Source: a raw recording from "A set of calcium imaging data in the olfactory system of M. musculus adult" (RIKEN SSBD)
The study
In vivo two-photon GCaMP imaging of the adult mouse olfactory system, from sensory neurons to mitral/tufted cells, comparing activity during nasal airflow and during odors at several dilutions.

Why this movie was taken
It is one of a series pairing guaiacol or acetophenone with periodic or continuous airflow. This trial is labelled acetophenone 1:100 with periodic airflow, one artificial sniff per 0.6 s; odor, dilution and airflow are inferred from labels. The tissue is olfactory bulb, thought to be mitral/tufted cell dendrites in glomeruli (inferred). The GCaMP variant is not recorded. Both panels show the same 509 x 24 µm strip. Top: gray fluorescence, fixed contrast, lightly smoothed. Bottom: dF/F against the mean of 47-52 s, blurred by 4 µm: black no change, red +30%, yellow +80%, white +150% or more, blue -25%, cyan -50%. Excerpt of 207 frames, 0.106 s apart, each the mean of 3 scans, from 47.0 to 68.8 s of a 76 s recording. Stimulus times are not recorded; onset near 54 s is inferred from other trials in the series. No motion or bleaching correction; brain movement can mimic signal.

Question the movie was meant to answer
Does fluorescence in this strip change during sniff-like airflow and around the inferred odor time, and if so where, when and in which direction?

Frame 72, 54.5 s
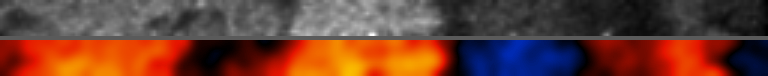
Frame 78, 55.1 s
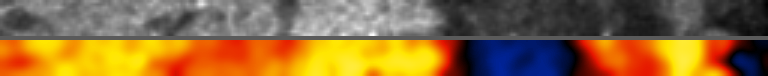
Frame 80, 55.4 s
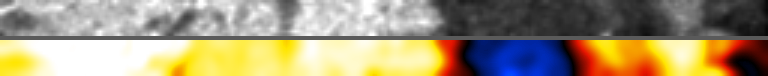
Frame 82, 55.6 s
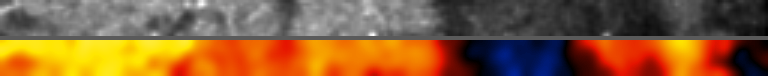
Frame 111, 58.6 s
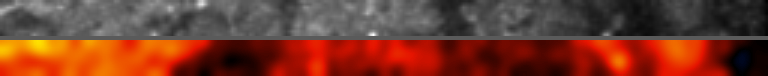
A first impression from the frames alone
Odor suppression of one glomerulus is sustained for one sniff, then becomes sniff-by-sniff dips and fades while neighbours stay fully driven. Seen: at 54.5 s the patch falls as both flanks rise. It stays 11-15% below its mean through the first cycle without its usual upturn. By 58 s it reaches about 11% above its mean in its neighbours' troughs and only about 6% below at their peaks. The bright neuropil and far stretch still peak near onset level at that time, so the suppression adapts faster than the excitation that might cause it. Established: suppressed mitral/tufted glomeruli are common. Inference: depressing lateral inhibition, adaptation of the inhibitory pathway, or returning airflow input to the patch.

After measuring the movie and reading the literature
A smell-silenced bulb patch recovers and overshoots
In one patch of a mouse's smell center, an odor pushes activity down for about one sniff, then activity climbs back over several sniffs while rising and falling opposite to its excited neighbours, and it overshoots when the odor stops, in all six trials viewed.

What cannot be tested comes first: there is no sensory-terminal imaging, GABA block, odor-free trial or odor sparing the neighbours here, so cause is open. All six trials appear to show one field, hence one patch.

The patch behaves as a unit: halves agree in the main movie. At odor onset it drops to -23 to -31% and stays there for one sniff cycle with almost no swing. Its mean then climbs through zero by cycle 7 and it overshoots to +67% after odor. The fall, rising minima and overshoot occur in 6 of 6 movies, covering two odor labels and both airflow modes.

The first reader's time course is largely right. Dip minima do fade, in 6 of 6. What does not fade is the swing: peak-to-trough rises from 0.07 to 0.39 in this movie, although growth is significant in only 3 of 6, and in 2 of 6 once the first two cycles are excluded. By cycles 6-10 the swing is mostly above baseline. In the three periodic trials its trough matches the normal airflow trough; in the three continuous trials it lies only 10-12% below a flat baseline. Late dips therefore cannot be told from late-phase excitation, which goes against my first reading of undiminished sniff-locked inhibition. The statement that neighbours stay fully driven holds for two of four regions here; mid and far peaks decline.

The rhythm is not merely airflow returning. In 3 of 3 continuous trials it is nearly absent before odor and appears in near antiphase during it. I favour pulse-linked suppression that weakens or is opposed by rising late-phase drive (untested, about 0.4). Adapting input suppression with rebound is a serious rival: in PMC8059884 suppressed calcium usually accompanied suppressed glutamate.

Processing could have contributed. Averaging three scans leaves 5.65 samples per cycle, so single-cycle extremes are under-sampled; fits over many cycles are safer. F0 includes the airflow rhythm in periodic trials, the detector offset is unknown, and the panel is 8-bit and smoothed, so percentages and growth of swing depend on scaling. A fluorescence floor may make cycle one look tonic. None of these produces a prompt fall, climb and overshoot in all six. The excerpt's end does not touch the event. Motion was checked in two movies only.

Suppressed mitral/tufted glomeruli and slow change across sniffs are known (PMC8059884), as is phasic inhalation-linked suppression that depends on baseline (PMC6597857). What may be new is only this sniff-resolved course, and the unreadable probable source (Iwata et al. 2017) may already plot it (record).

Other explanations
1. Receptor or OSN-input suppression that adapts and rebounds (about 0.3). For: suppressive MT calcium responses were usually accompanied by suppressed glutamate (PMC8059884). No test here.
2. Single adapting or depressing lateral inhibition, the first reader's (about 0.15). For: minima rise in 6 of 6 while bright and left peaks nearly hold in periodic acetophenone. Against: peaks above baseline, overshoot, and neighbour cycle-mean fluorescence also falls 9-37% across all regions and movies, so part of the fading may follow weaker neighbours.
3. Delayed, late-phase odor excitation of the patch after an early suppression, without persistent inhibition (about 0.1 alone; it overlaps the best explanation). For: late peaks +0.10 to +0.30 in 6 of 6.
4. Return of the patch's own airflow rhythm (below 0.05 alone). Possible contributor in periodic trials: amplitude and trough return to pre-odor values. Against: continuous trials, and lead changes from 0.14 to about 0.25 s in acetophenone.
5. Fluorescence floor or multiplicative scaling making the first cycle look tonic and the swing grow. Partial test: dividing swing by the cycle's mean fluorescence still gives 0.10 to 0.36 in 116 and 0.19 to 0.42 in 115, but it flattens growth in 117 and 113. True offset unknown, so not excluded.
6. Neuropil light: positive and in phase, cannot make the fall; contaminates patch edges. About 0.02.
7. Motion, bleaching, haemodynamics: about 0.01-0.02; registration done for 2 of 6 movies.

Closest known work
Nearest: PMC8059884 (opened in passages). Same: mitral/tufted glomeruli under repeated inhalation with facilitating, adapting, biphasic and suppressive responses. Differs: suppressive traces low-pass filtered at 0.5 Hz, so sniff-resolved suppression was not separated in the passages read. Left as new: only the sniff-resolved course of one suppressed patch, with periodic and continuous airflow compared.
PMC6597857 (opened in passages): phasic inhalation-linked suppression in 9% of MC-odor and 2% of sTC-odor responses, also with clean air; detection depends on baseline. Differs: averages over single inhalations.
PMC11908152 (opened in passages): suppressed MTC glomeruli, suppression rising with excitation; differs: concentration series.
PMC3610170 (opened in passages): MTC glomerular sniff dynamics; no matching suppressed glomerulus in passages read.
PMC7335155 (opened in passages): mixture antagonism in OSNs; background for rival 1 only.
Iwata 2017, Inagaki 2020, Economo 2016, Diaz-Quesada 2018: not opened, seen as citations.

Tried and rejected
My first claim that dips persist or grow generally: withdrawn; growth is significant in 3 of 6 movies (2 of 6 after the first two cycles), and minima rise in 6 of 6. Motion: rejected in the 2 movies registered. Neuropil as cause of the fall: rejected by sign, and the climb survives correction. Single-trial fluke: rejected, 6 of 6. Airflow rhythm alone: rejected by 3 of 3 continuous trials. A one-pole sharpening with assumed 0.3 s decay gave late lower limits (5th percentile) of -0.37 to -0.47, below pre-odor in 3 of 3 continuous trials but not in 3 of 3 periodic ones; too dependent on the assumed decay to decide. Floor effect: not excluded. One planned search was refused for lack of quota.

